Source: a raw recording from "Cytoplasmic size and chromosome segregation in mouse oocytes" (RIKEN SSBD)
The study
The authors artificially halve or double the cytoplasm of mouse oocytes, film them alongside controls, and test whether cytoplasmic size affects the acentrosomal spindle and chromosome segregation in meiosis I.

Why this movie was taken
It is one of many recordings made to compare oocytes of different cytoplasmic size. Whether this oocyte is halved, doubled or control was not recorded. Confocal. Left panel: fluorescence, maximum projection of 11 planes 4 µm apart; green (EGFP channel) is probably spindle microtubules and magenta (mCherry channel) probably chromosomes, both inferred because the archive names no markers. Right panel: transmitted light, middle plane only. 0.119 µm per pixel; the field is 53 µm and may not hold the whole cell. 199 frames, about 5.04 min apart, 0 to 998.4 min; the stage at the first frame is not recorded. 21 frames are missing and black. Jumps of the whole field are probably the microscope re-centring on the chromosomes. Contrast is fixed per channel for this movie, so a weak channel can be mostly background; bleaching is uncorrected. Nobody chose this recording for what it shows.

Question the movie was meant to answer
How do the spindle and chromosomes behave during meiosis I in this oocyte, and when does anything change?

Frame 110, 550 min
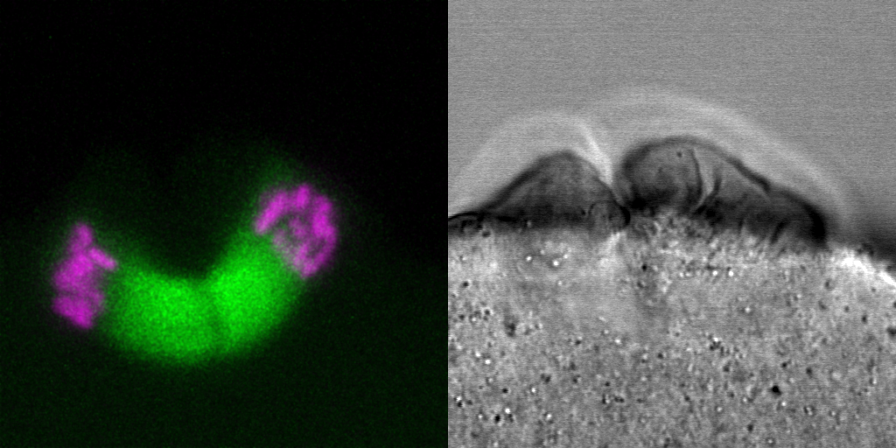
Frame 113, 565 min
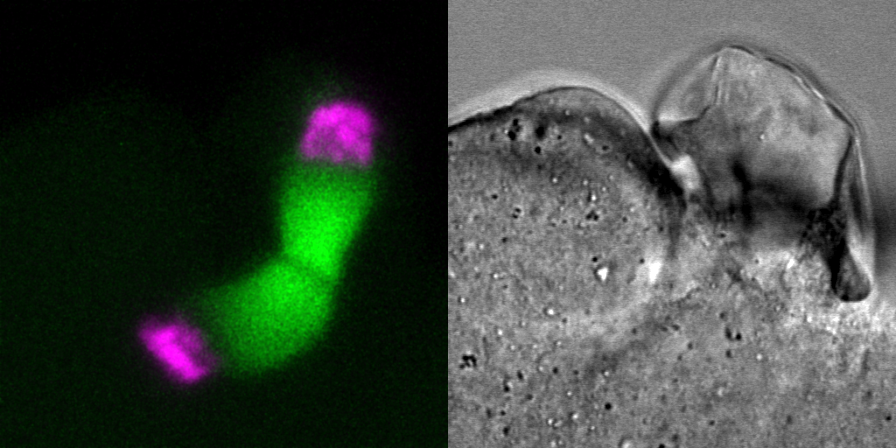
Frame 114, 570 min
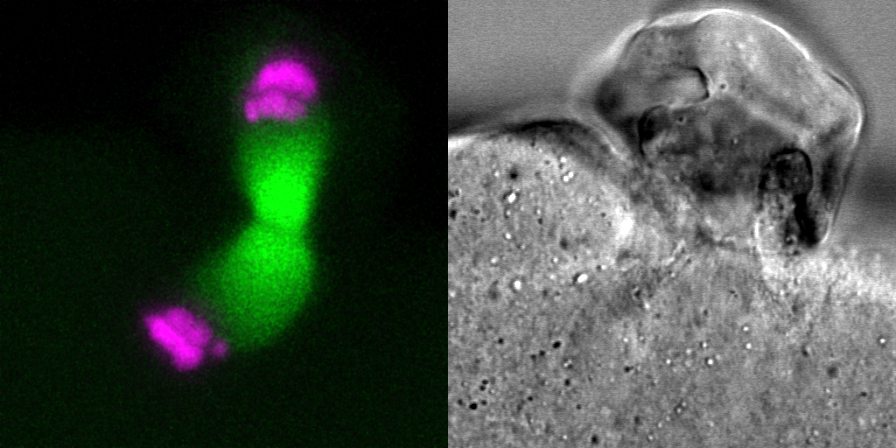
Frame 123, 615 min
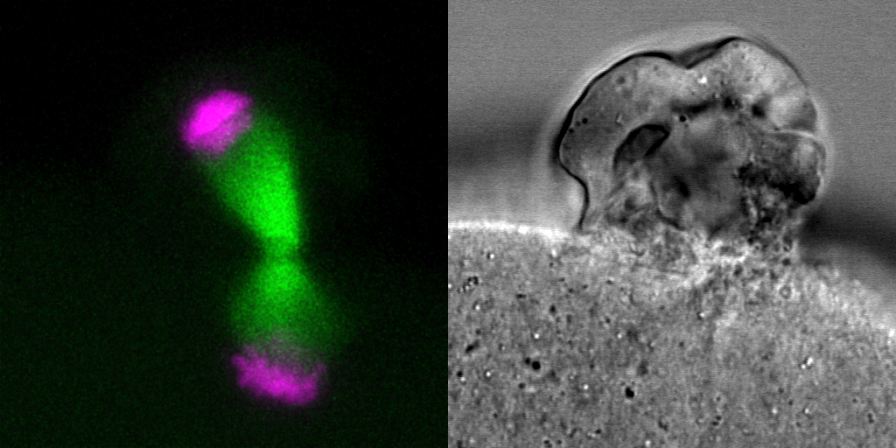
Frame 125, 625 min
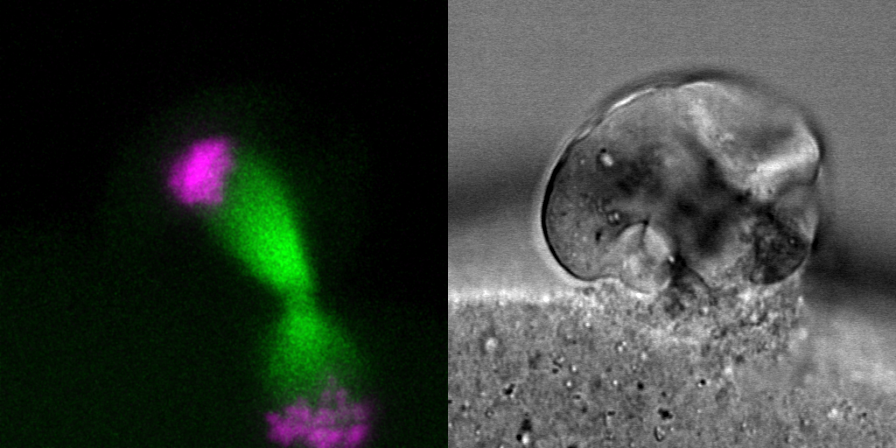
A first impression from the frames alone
Anaphase I starts parallel to the cortex, raises a bulge over each chromosome set, then one set wins as the spindle swings. Seen: at 550 min two organelle-poor bulges flank a cleft, each over one chromosome set, and the central spindle is bent into a U. By 565 min one set is inside a large protrusion, and the other bulge has become an organelle-filled shoulder that subsides. Established: mouse meiosis I spindles are usually described as reaching the cortex pole-first, while paired protrusions and rotation are known from anaphase II. Inference: meiosis I can recover polar-body asymmetry by a late symmetry-breaking step, perhaps needed here because the spindle lay parallel under the cortex. If so, which set is discarded is decided after homologues separate. One oocyte cannot show that cytoplasmic size matters.

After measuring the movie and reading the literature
Egg makes two bulges, then keeps one
In one mouse egg's first meiotic division the spindle lay almost flat under the surface when the chromosomes separated, the surface rose into two nearly equal bulges with a one-sided notch between them, and over about 35 minutes the spindle swung upright so that one chromosome set ended up in a protrusion that became the polar body.

Mouse oocytes discard one set of homologues in a small first polar body, usually by sending the spindle to the surface end-on. In this oocyte it lay flat. The cause of what followed is untested: no cortical marker was imaged, depth is collapsed by projection, and two frames (108, 111) are missing at key moments.

In the frames measured from 85 to 107 the spindle lay within 14 degrees of the local surface, and when the sets first separated its poles were 4.1 and 4.0 um from the surface, which had flattened above them. Ten minutes later two bulges stood 5.7 and 6.3 um above a cleft at the midzone, visible in the single-plane transmitted image and in the faint green of the cytoplasm. Projection cannot have made the cleft. The notch was on the near side only. The bulges sat medial to the sets rather than squarely over them. The line joining the sets then turned from 5 to 83 degrees in about 35 minutes. The right set stayed near the surface of a protrusion; the left lay 26 um deep by frame 113, beneath a lobe of ordinary cytoplasm.

Was the winner already favoured? In the main movie the right pole was nearer the surface in only 9 of 23 frames before and at separation, and the left was on average 0.65 um nearer. At 110 the losing bulge was the taller. So in-plane position did not forecast the outcome here. In L32 it did: its right pole was nearer in 10 of 10 frames, bulged first, and led. Tilt in depth remains a possible hidden bias.

Across the other movies, two bulges appear in 1 of 3 (L32), L20 is compatible but unresolved, and L5 showed no anaphase. A parallel spindle with two near-equal bulges was seen only here. No pole-first division was available as a control.

The sequence resembles anaphase II, where two protrusions and a near-side furrow form an unstable balance that ends in rotation. The nearest meiosis I work reports early near-side furrowing by non-perpendicular spindles, and recovery of asymmetry when one pole protrudes. What is left is modest: two near-equal bulges and an early cleft that still resolved asymmetrically, in one oocyte of unknown size group. Displacement of cytoplasm by the furrow, or spindle migration, could explain the bulges instead. Nothing links this to cytoplasmic size. The source abstract does not mention it; the paper could not be opened.

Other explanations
1. Choice already biased before anaphase. Against, in the main movie: right pole nearer in only 9 of 23 frames and equal at 107. For: L32, nearer pole won. Tilt in depth in the main movie is untested. About 0.35 as a contributor.
2. Formin-driven spindle migration pushes one pole out, without chromosome-induced bulging. For: published in MI; the first polar body can form without functional Cdc42/N-WASP. Against: two near-equal bulges before either set had moved outward. About 0.3 as main driver.
3. Bulges are cytoplasm displaced by the near-side furrow. For: they lie medial to the sets, flanking the notch, and the left lobe is organelle-filled by 112. Against: both look organelle-poor at 109, though focus weakens this. About 0.3.
4. Artefact. Projection could hide depth tilt and make a bulge seem to overlie a set. It cannot create the cleft, which is seen in the single-plane transmitted image and in the green projection at both 109 and 110. Field jumps change position, not shape. About 0.02 for the bulges; tilt stays open.
5. Effect of cytoplasmic size or manipulation: not testable, group unrecorded.

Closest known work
Nearest: PMC6168559 (opened), untreated mouse MI oocytes. Non-perpendicular cortical spindles furrow early on the near cortex only (n=11); with no protruding pole, cleavage is near-symmetrical; with one pole anchored, migration and protrusion give asymmetry (n=13, Fig. 8f). Same: MI, non-perpendicular start, late recovery. Differs: the passages read describe one protruding pole and delayed furrowing in recovering oocytes; here two bulges and an early cleft precede recovery. Its movies were not viewed and may contain such a case. It cites an MI report of a parallel spindle rotating 90 degrees (Elbaz 2010, not opened).
PMC8448345 (opened): anaphase II; two protrusions, one-sided furrow, stochastic rotation, collapse of the losing protrusion. Same sequence, other division, with mechanism.
PMC3179692 (opened): MII cap protrusion and unilateral furrow rotate the spindle.
PMC3690527 (opened): Cdc42-GTP in two protrusions in anaphase II, over one set in first polar body formation.
PMC3256179 (opened): symmetrical MI division from central chromosomes; different cause.
PMC7341875 (opened): MI anaphase spindle size and speed; no two-bulge case in passages read.
Left as new: two near-equal bulges with an early cleft in MI that still recovers asymmetry, in one oocyte.

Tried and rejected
The bulge-height profile failed on L32 frames 193-198 (35.6 um everywhere; the profile was not usable there) and on L20 (flat); only L32 frame 199 gave 6.8 and 2.4 um, so these movies are judged by eye. At main frames 112-113 the profile is distorted by the rotated axis. Two-cluster angles before 107 are not spindle angles because the plate is unsplit. Curvature fits failed for L20 and outlines were wrong for L32 frames 188-190; a check replaced the L32 pole distances. A check did not label left and right poles; a check did. Size group could not be inferred from the 27-30 um local radius. My first draft gave the swing as about 15 minutes; the angles show about 35.

